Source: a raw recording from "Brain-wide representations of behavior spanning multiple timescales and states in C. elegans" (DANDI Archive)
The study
The authors record neurons across the head of freely crawling adult C. elegans while measuring locomotion and feeding, to ask how neurons represent behaviour, over which timescales, and how this depends on the animal's state.

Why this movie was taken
It is one of 38 worms in the collection, some given one brief heat pulse halfway through about 16 min. This young adult (NeuroPAL strain SWF702) gets an infrared-laser pulse at about 16 s of the clip (about 10 C warming for 1 s, gone within 3 s). Left: nuclear GCaMP (brighter with calcium) as recorded on a tracking stage. Top right: the same, centred and rotated to hold the head roughly still. Bottom right: calcium-insensitive red nuclear markers, aligned alike; changes shared with it are motion or focus. Spinning-disk confocal, maximum projection over depth, one volume per 0.6 s; 100 volumes (775-874 of 1615), 0-59.55 s. Pixels 0.36 µm; contrast fixed. Neurons are not identified; fast movement smears nuclei; bleaching is uncorrected. Reversals scored separately: 9.6-22.9, 34.9-37.9 and 48.7-56.6 s.

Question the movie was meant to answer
Does GCaMP signal in head nuclei change, relative to red, around the heat pulse or with crawling direction, and if so in which nuclei, when and for how long?

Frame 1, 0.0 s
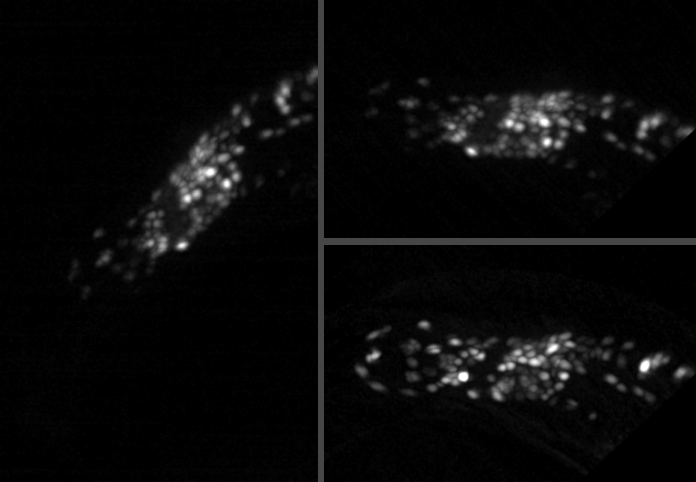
The head nervous system of this young adult combines sensory input with the worm's own motor state to decide whether it crawls forward or backs up. Neuronal cell bodies crowd into ganglia around the pharynx. Here a smaller anterior group of nuclei is separated from the dense main ganglia by a nucleus-poor gap, probably the nerve ring, where head neurons make most of their synapses; more nuclei trail behind toward the body. When a neuron depolarises, calcium enters and nuclear GCaMP brightens, with a lag and smoothing over seconds.

In other recordings, AVA, AVE, AIB and RIM are active in reversals, AVB and RIB in forward runs, while AFD and other thermosensory neurons detect warming. The heat pulse will ask how such a circuit responds, but it lands inside a reversal scored from 9.6 s, so heat and backing responses may overlap.

For now no reversal is scored, so the worm is probably crawling forward, with its head gently curved. A handful of nuclei stand out in GCaMP, including one beside the gap that is unremarkable in the red marker, while the brightest anterior red nucleus is not matched. That could reflect tonic calcium or unequal expression; only change over time will tell.

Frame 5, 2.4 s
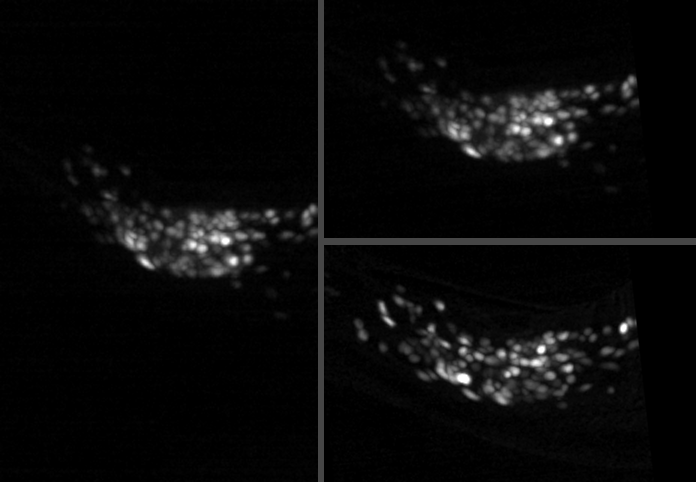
The worm swings its head from one side to the other, probably as part of the bending wave that drives forward crawling, since no reversal is scored. The original curve persists at 0.6 s. By 1.2 s the nose has switched to the opposite side, and the bend remains deep through 2.4 s. The nose curls toward the side carrying the chain of nuclei that leads into the body, probably the retrovesicular ganglion and ventral cord, which would make this a ventral bend.

Muscle shortening on the inner side would produce such a bend. In other work, SMD and RMD motor neurons alternate between dorsal and ventral muscles to shape head swings, but those cells cannot be picked out here.

GCaMP shows no clear switch to match: the nucleus beside the gap and the few brightest ones in the main ganglia stay bright through both bends. Their activity is therefore not obviously tied to bend direction, although nuclear calcium may be too slow to follow a single swing. The anterior group's brighter look partly reflects crowding, also seen in red.

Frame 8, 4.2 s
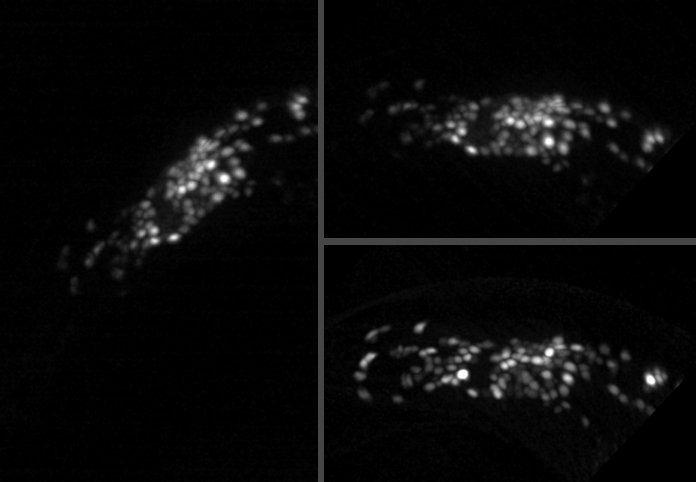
The worm releases the earlier head bend and flexes toward the opposite side, continuing the side-to-side rhythm expected of forward crawling, with no reversal scored. Its head has nearly straightened by 3.0 s, is arched the other way by 3.6 s, and by 4.2 s the curve extends into the neck. Muscles on the former outer side have probably taken over the shortening as their opponents relaxed.

Unbending also spreads out the nuclei that flexion had crowded together, so the nucleus-poor gap shows clearly again. A second row of nuclei trailing from the main ganglia, on the side opposite the first, makes my earlier ventral assignment insecure.

GCaMP still shows no convincing switch with the bend. The nucleus beside the gap and one near the rear of the main ganglia remain bright without matching prominence in red, favouring sustained calcium or strong expression over a bend-locked signal. The cluster farther back, returning to view, is bright in both channels, so its appearance does not indicate activation.

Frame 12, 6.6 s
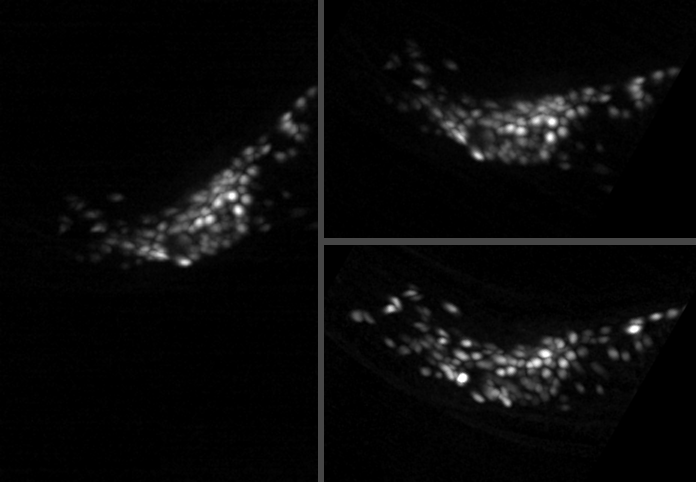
The worm passes a new bend from nose to neck, as expected when forward crawling propels the body with a backward-travelling wave. At 4.8 s the nose has already turned back toward the side it favoured at 2.4 s while the neck keeps its older, opposite curve, making an S. The neck straightens over 5.4-6.0 s, and by 6.6 s the head and neck form one deep arc. In other work, stretch-sensitive coupling between motor neurons helps hand bending on to the next segment.

Behind the rear cluster, nuclei now continue in single file on the inner side of this curve. That strengthens the ventral-cord reading, so this bend is probably ventral after all.

The nucleus beside the gap and two nuclei near the rear of the main ganglia stay bright in GCaMP through the bend change. The small shift in relative brightness between the rear pair could be overlap or smear, so no neuron clearly switches activity before the coming reversal.

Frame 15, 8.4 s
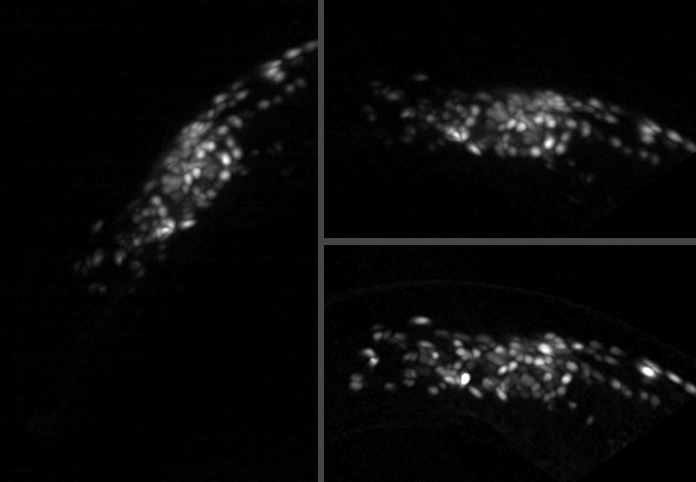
The worm completes another half-cycle of its forward-crawling rhythm, swapping the ventral bend for a probably dorsal one, while its head circuit begins to shift. The ventral bend has partly released by 7.2 s, the head is straight by 7.8 s, and by 8.4 s head and neck form a shallow arch with the presumed ventral-cord nuclei on its outer side. Like bends recur at about 2.4 and 6.6 s and opposite ones at about 4.2 and 8.4 s, so a full cycle takes roughly 4 s. Alternating dorsal and ventral muscle contraction probably drives it.

In GCaMP, the nucleus beside the gap and one at the dorsal rear of the main ganglia remain bright, but both have eased by about a fifth from their early level while their red signal holds. Over the same interval a faint nucleus on the ventral side at the rear of the anterior group brightens from about 6 s to roughly 1.7 times its earlier level, with little red. Each change is small and the tissue is reshaping, but they run in opposite directions, and recorded forward speed is also dropping. Forward drive may be waning ahead of the reversal scored from 9.6 s.

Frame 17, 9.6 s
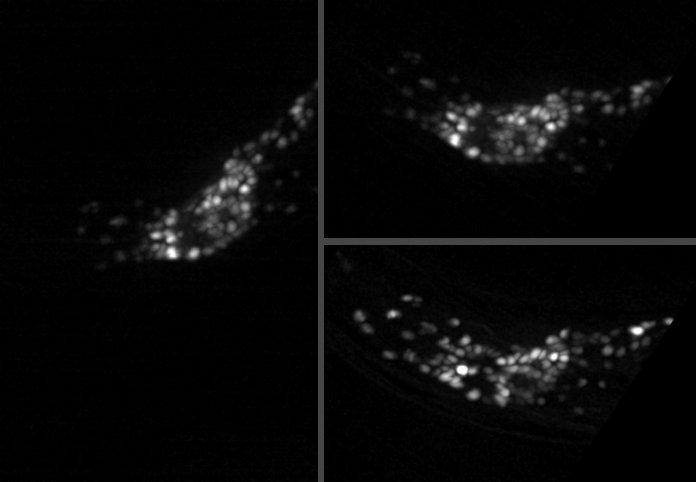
The worm reaches the scored start of its reversal while still making another probably ventral head bend, so the switch in direction has not yet visibly broken the head rhythm. By 9.0 s the neck has straightened and the nose has started toward the presumed ventral-cord side. By 9.6 s head and neck form one curve, with that cord on the inside. The nose made the same turn at about 4.8 s, so the cycle of roughly 4 s is still on time. Backing is usually driven from the body by command interneurons such as AVA, and this view of the head alone cannot show when thrust reverses.

The ventral nucleus at the rear of the anterior group is still climbing and now has about twice its early GCaMP, with red unchanged, so a slow calcium rise precedes the scored onset by about 2 s. A few neighbours in the same group stand out more at 9.6 s than at 9.0 s, without an equally clear gain in red; less smear and overlap could also concentrate their signal. The nucleus beside the presumed nerve-ring gap remains fairly bright, and several rear nuclei do too, so the forward-crawling pattern has not yet collapsed.

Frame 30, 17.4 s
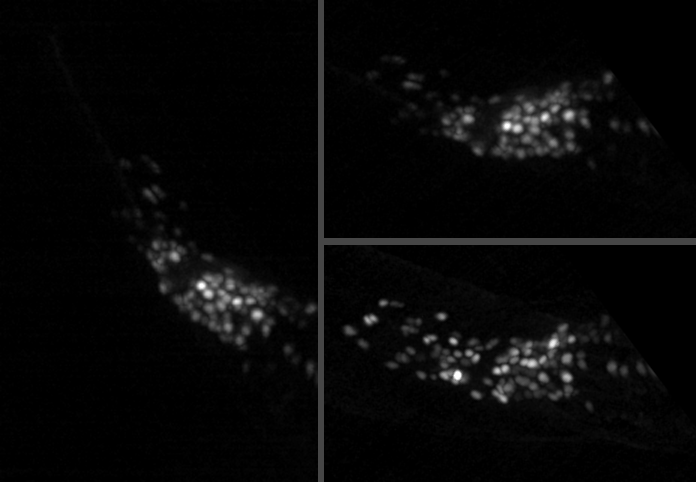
The worm's head circuit switches to a backing state within about 2 s of the scored onset, well before the heat pulse. The nucleus at the rear of the anterior group reaches roughly four times its early GCaMP by 11.4-12.6 s, and the nucleus behind the presumed nerve ring rises by 13.2 s, without matching gains in red. One farther back also recovers. Meanwhile the nucleus beside the gap, bright in forward crawling, fades from about 10 s to half its early level by 12.6 s while its red holds. AVA, AVE, AIB and RIM rise this way elsewhere, and RIB and AVB oppositely (PMC11326294), but these cells are unidentified.

Head swings stay as deep as in forward crawling, but the neck now bends and unbends before the nose, as expected when the body wave runs toward the head.

At 16.8 s, just after the pulse, GCaMP across the head falls by more than a third relative to red. It is still about a tenth low at 17.4 s. Other heated worms show such a dip and unheated ones do not, so warming probably dims the indicator itself. The rear-anterior nucleus halves, more than the general loss, so its calcium may have fallen too. The rearward partner of the nucleus behind the ring instead brightens by half at 17.4 s, opposing the dimming, a possible heat response.

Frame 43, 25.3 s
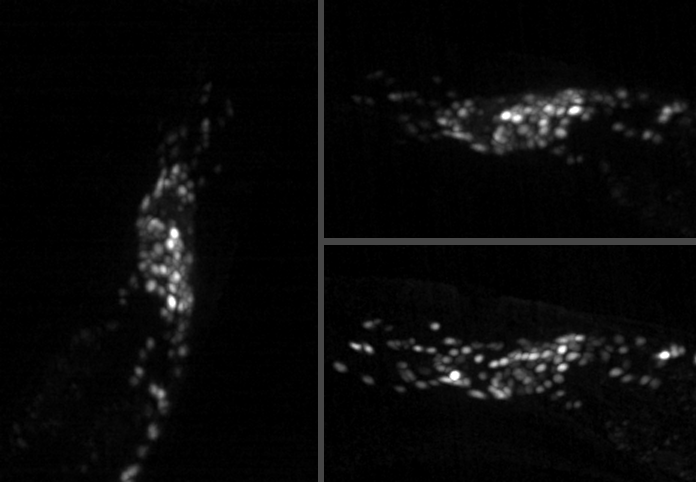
The worm ends its reversal and turns, and part of the circuit leaves the backing state while another part does not. The nucleus at the rear of the anterior group, dimmed after the pulse, recovers gradually from 18.0 s to near its former level at 21.7 s. It falls from 22.3 s, just before the reversal ends at 22.9 s, and is low by 25.3 s with no matching loss in red. Its high state therefore seems tied to backing, interrupted around the pulse. The nucleus beside the gap stays near its minimum.

Just behind the presumed nerve ring, the rearward partner of the bright nucleus doubles its GCaMP from before the pulse to about 20 s and stays high to 25.3 s. A nucleus at the rear of the main ganglia, already rising before the pulse, climbs strongly from 17.4 to 19.2 s. Both outlast the reversal. The partner's sudden start makes heat a good candidate for it; continued backing could explain the rear one, and turning or slow nuclear calcium clearance could prolong either.

At 22.9 s the head bends deeply, probably ventrally, and swings about 100 degrees by 24.1 s, then straightens by 25.3 s on a markedly different heading. Reversals elsewhere often end in such turns through SMDV and RIV (PMC11326294), not identifiable here.

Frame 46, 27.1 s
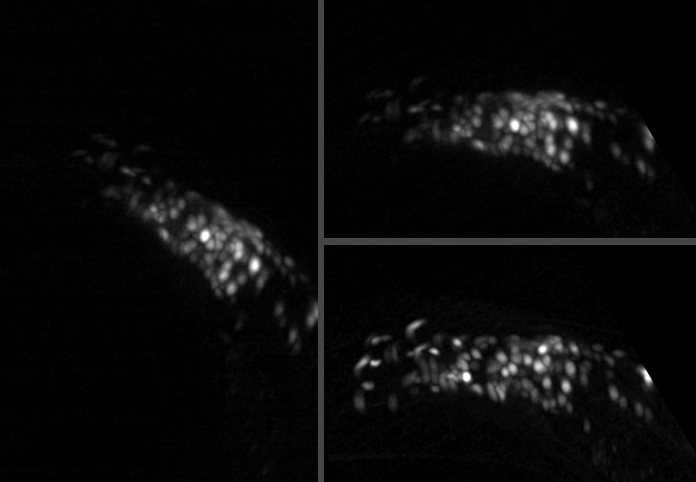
The worm follows its post-reversal turn with a swing toward the opposite side, probably as forward crawling resumes. Nose and neck tilt progressively through 26.5 s, then flex quickly into an arch by 27.1 s. The presumed ventral-cord chain lies on the outer side at 26.5 s, so this is probably a dorsal bend, with dorsal muscles shortening after the ventral turn.

The group left active after backing now begins to split. Just behind the presumed nerve ring, the rearward member of the bright pair loses almost half its GCaMP between 25.3 and 27.1 s with no fall in its faint red signal, so its calcium is probably dropping about 2-4 s after the reversal. Its partner and the nucleus at the rear of the main ganglia stay very bright, close to the brightest value the recording can show, so a slow decline in them would be hidden. Continued calcium entry and slower clearance both remain possible.

The reversal-linked anterior nucleus stays low, while the nucleus beside the gap begins to brighten again from its minimum, as a forward-active neuron would.

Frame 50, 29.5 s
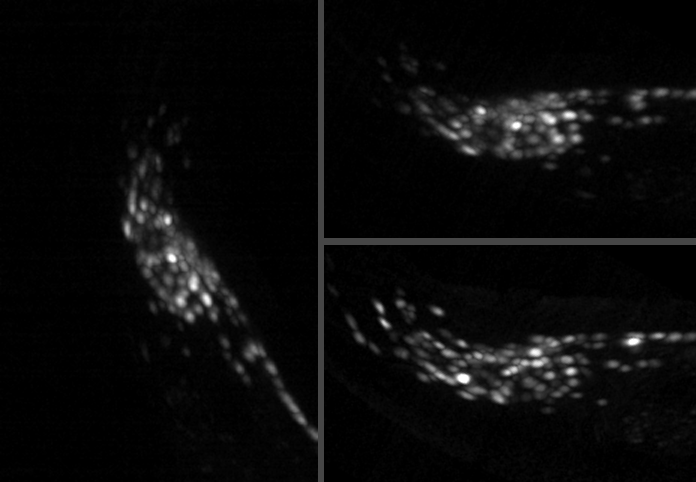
The worm snaps from the dorsal bend into a probably ventral one, and its head rhythm is now less regular than before the reversal. The nose switches sides between 27.1 and 27.7 s and the flexion holds through 28.3 s. The head partly straightens at 28.9 s, then the nose bends ventrally again by 29.5 s without a full dorsal swing. Ventral neck muscles probably relax only briefly before shortening again. The ventral-cord file, now in view along the straightened neck, lies on the inner side, supporting this orientation.

The circuit returns toward its forward pattern. The nucleus beside the gap has recovered to most of its early GCaMP by 28.3 s without a matching gain in red. At the rear of the anterior group, a ventral nucleus roughly triples from 27.1 s to stand out by 29.5 s. It is a different cell from the reversal-linked nucleus, which lies immediately behind it and stays dim. Its calcium may be rising with forward crawling or ventral bending. The nucleus behind the presumed ring stays bright. Its former partner has gone dim, and the rear nucleus has begun a slow decline.

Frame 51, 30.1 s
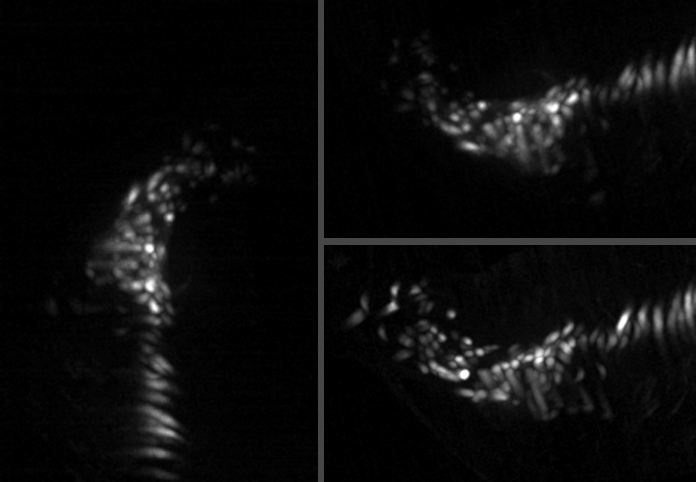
The worm commits to the ventral bend it had just begun, curling nose and neck around the ventral-cord side within 0.6 s. The anterior nuclei stay fairly round while the cord nuclei smear crosswise in both channels. The neck is therefore sweeping sideways fast while the anterior head is nearly still during this volume, so stage motion alone is an unlikely cause. Ventral muscles probably shorten strongly as their dorsal partners relax, whether as a deep swing or the start of a turn.

Calcium changes little by comparison. The ventral nucleus at the rear of the anterior group and the one behind the presumed nerve ring both stay bright in GCaMP, without matching prominence in red, and the nucleus beside the gap holds its recovered level. Near the rear of the main ganglia, two nuclei are conspicuous, although crowding on the inner side of the bend may exaggerate them; the rearmost is no brighter than at 29.5 s. The streaked, fainter dorsal nuclei look similar in red and give no evidence of a calcium fall.

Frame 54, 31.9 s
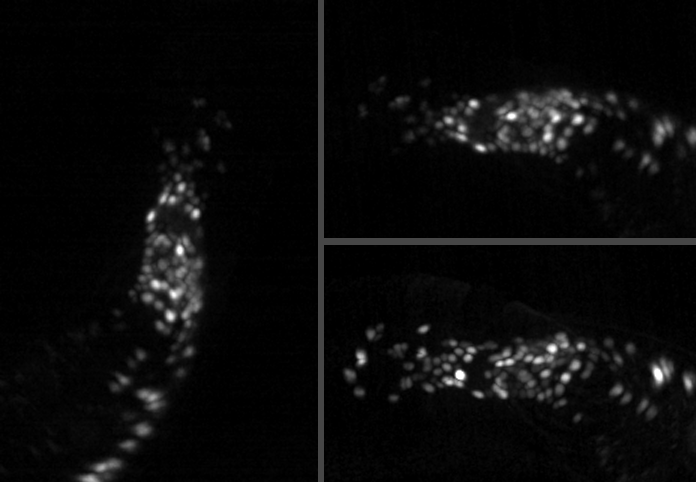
The worm lets go of its ventral bend and swings back dorsally, so the curl begun at 30.1 s was mostly a deep swing. The head is already opening by 30.7 s and is almost straight by 31.3 s. By 31.9 s the neck arches with the presumed ventral cord on its outer side, probably because dorsal neck muscles now shorten as ventral ones relax. Dorsal curvature was last clear at 27.1 s, so this one irregular cycle took nearly 5 s, a little slower than before the reversal.

The ventral nucleus at the rear of the anterior group stays bright in GCaMP through this switch, peaking when the head is straight at 31.3 s, which weakens a simple link to ventral bending. Activity tied to forward crawling fits better, although slow calcium clearance could bridge 1.8 s. The nucleus beside the gap has regained its early forward-crawling level, without matching red. The nucleus behind the presumed nerve ring also persists. Unbending resolves three bright nuclei near the rear of the main ganglia; the dorsal one has been recovering since the reversal, while the rearmost is still slowly fading.

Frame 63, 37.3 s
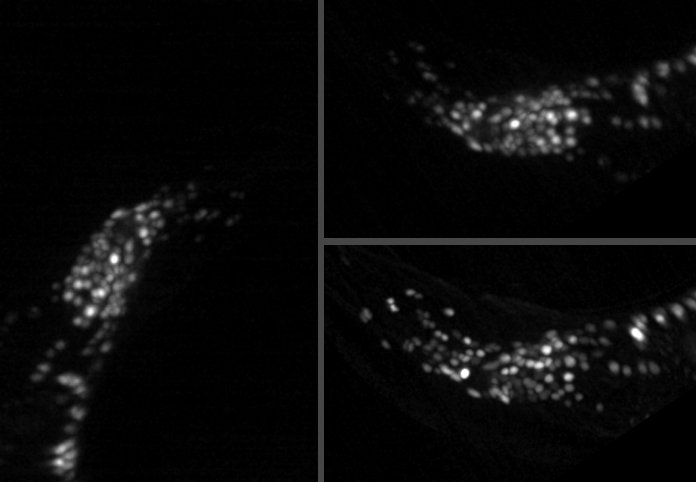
The worm breaks off its forward run and backs up briefly, and its head circuit again moves toward the backing state. At 34.9 s, the scored reversal onset, nuclei streak lengthwise in both channels, so the head was moving fast along its own axis, as a sudden lunge would produce. Streaks cannot give its direction, and stage motion may contribute. The neck is still dorsally arched at 36.1 s, but by 37.3 s the head is deeply bent with the presumed ventral cord inside, so ventral muscles have probably shortened before the scored end at 37.9 s, perhaps to start a turn.

The reversal-linked nucleus at the rear of the anterior group, dim until 34.3 s, more than doubles its GCaMP by 36.7 s without matching red, reaching about two thirds of its first-reversal level. The nucleus beside the gap falls by about a third over the same 2 s. The exchange therefore occurs in a brief reversal too, more weakly, and here without an earlier build-up. The neighbouring ventral nucleus fades, but it had been declining since about 32 s, during forward crawling, so direction does not simply explain it. The nucleus behind the presumed ring, slightly lower before the reversal, brightens again as backing proceeds.

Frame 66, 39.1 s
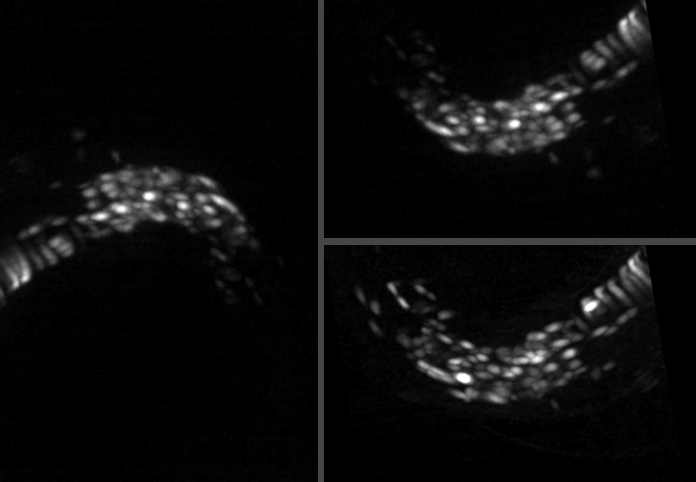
The worm leaves its brief reversal through a ventral turn, completing the bend it had already begun while backing. From the scored end at 37.9 s, the curve deepens and spreads: by 39.1 s nose, head and neck form one arc with the presumed ventral cord inside, and the nose has swung well toward that side. Crosswise smearing of cord nuclei in both channels suggests a fast neck sweep. Ventral muscles probably shorten together along this length, redirecting the next forward run, as after the first reversal, though a deep swing that soon releases would look the same so far.

The bright nucleus at the rear of the anterior group, with only modest red nearby, is the reversal-linked one that rose during backing. It has not fallen since the scored end and is if anything brighter at 39.1 s, whereas it was already falling as the first reversal ended. Slow calcium build-up, the turn itself or inner-side crowding could each sustain it. The nucleus beside the gap stays at its reduced level, so the backing pattern outlasts backing by at least about a second. The nucleus behind the presumed ring and two rear nuclei stay bright throughout.

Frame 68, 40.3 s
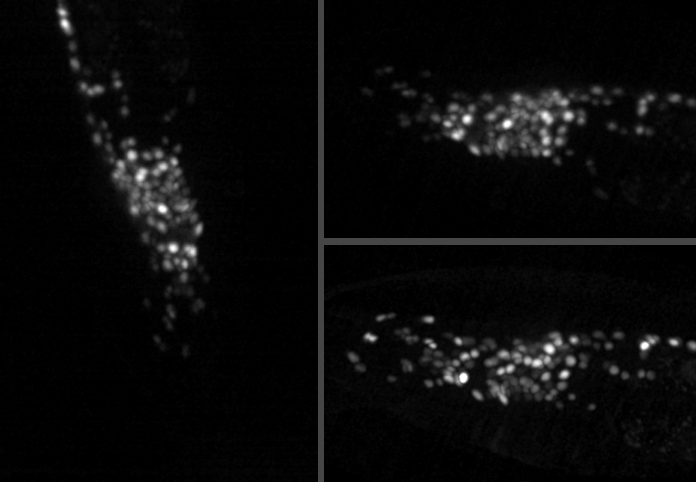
The worm completes a real reorientation. From 39.1 s the nose turns only a little further, while the neck rotates by roughly 90 degrees to line up behind it. At 39.7 s the neck is still sweeping, with its cord nuclei smeared crosswise in both channels; by 40.3 s the head and neck are nearly straight and those nuclei are sharp. A swing that simply released would have carried the nose back toward the neck's old axis, so this argues against the alternative I left open at 39.1 s. The ventral contraction has probably passed backward into the body beyond view as the anterior muscles relaxed.

Calcium changes little as the geometry changes. The reversal-linked nucleus at the rear of the anterior group stays bright in GCaMP without matching prominence in red as the presumed nerve-ring gap reopens, now 2.4 s after backing stopped. Crowding is therefore a poor explanation for it, although slow clearance or turn-related activity is not excluded. The nucleus beside the gap has not yet recovered, so the circuit lags behind the return to forward movement. The nucleus behind the ring also persists, as do bright nuclei near the rear of the main ganglia.

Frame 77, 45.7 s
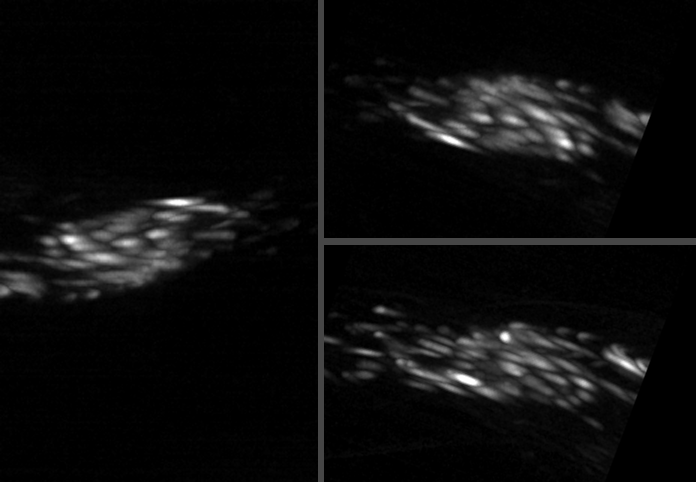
The worm resumes forward crawling with wide head swings, and its forward-active nuclei come back. From 40.3 to 42.7 s the head rotates dorsally by about 90 degrees, swings ventrally by 43.9-44.5 s, then back by 45.7 s, now swinging about a heading well ventral of the one before the reversal. At 45.7 s lengthwise streaking in both channels points to fast axial movement, perhaps with stage catch-up. No reversal is scored here, so the similar streaks at 34.9 s were weak evidence for a backward lunge.

The dorsal-edge nucleus beside the presumed nerve-ring gap, low since the reversal, nearly doubles by 43.3 s and is brighter still at 45.1 s, without matching red. It keeps its position and behaviour from the earlier forward runs, so its calcium probably follows forward crawling rather than bend phase. The bright nucleus at the dorsal rear of the main ganglia rises with it.

The reversal-linked nucleus at the rear of the anterior group falls by about a third by 41.5-42.7 s, then climbs again by 44.5 s although the worm is moving forward, so it does not simply report direction. The nucleus behind the ring declines slowly, as it did in the first forward run.

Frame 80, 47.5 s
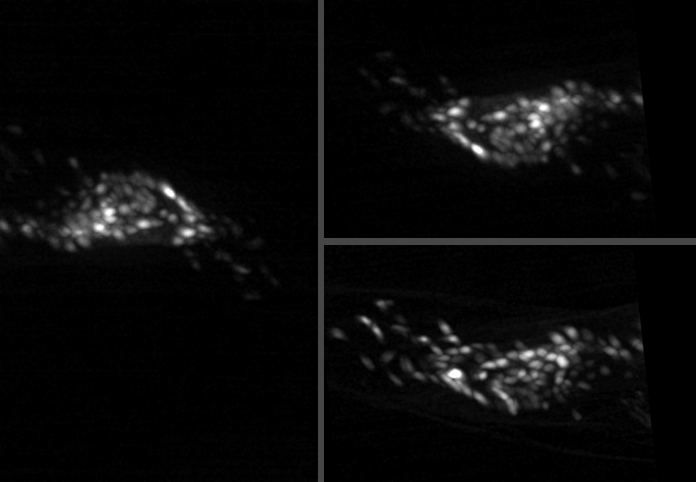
The worm keeps crawling forward and completes another half-cycle of its head rhythm, going from a dorsal swing to a probably ventral bend. At 46.3 s the neck curves dorsally while the nose already tips toward the presumed ventral-cord side. By 47.5 s head and neck flex together around that side, probably as ventral muscles shorten and dorsal ones lengthen. Lengthwise streaks in both channels at 46.9 s may come from body or stage motion.

The dorsal-edge nucleus beside the presumed nerve-ring gap stays at its highest GCaMP in both bends, without matching red, so sustained calcium during forward crawling still fits better than bend phase. At the rear of the anterior group, the reversal-linked nucleus is also high and has been for about 3 s, through dorsal and ventral bends alike, with little red. As before the first reversal, it is up ahead of the reversal scored from 48.7 s, now while its forward-active opposite is still bright, so the two are not strict opposites.

The nucleus behind the ring is still distinguishable but continues to ease from its post-reversal level. Two bright nuclei at the rear of the main ganglia persist.

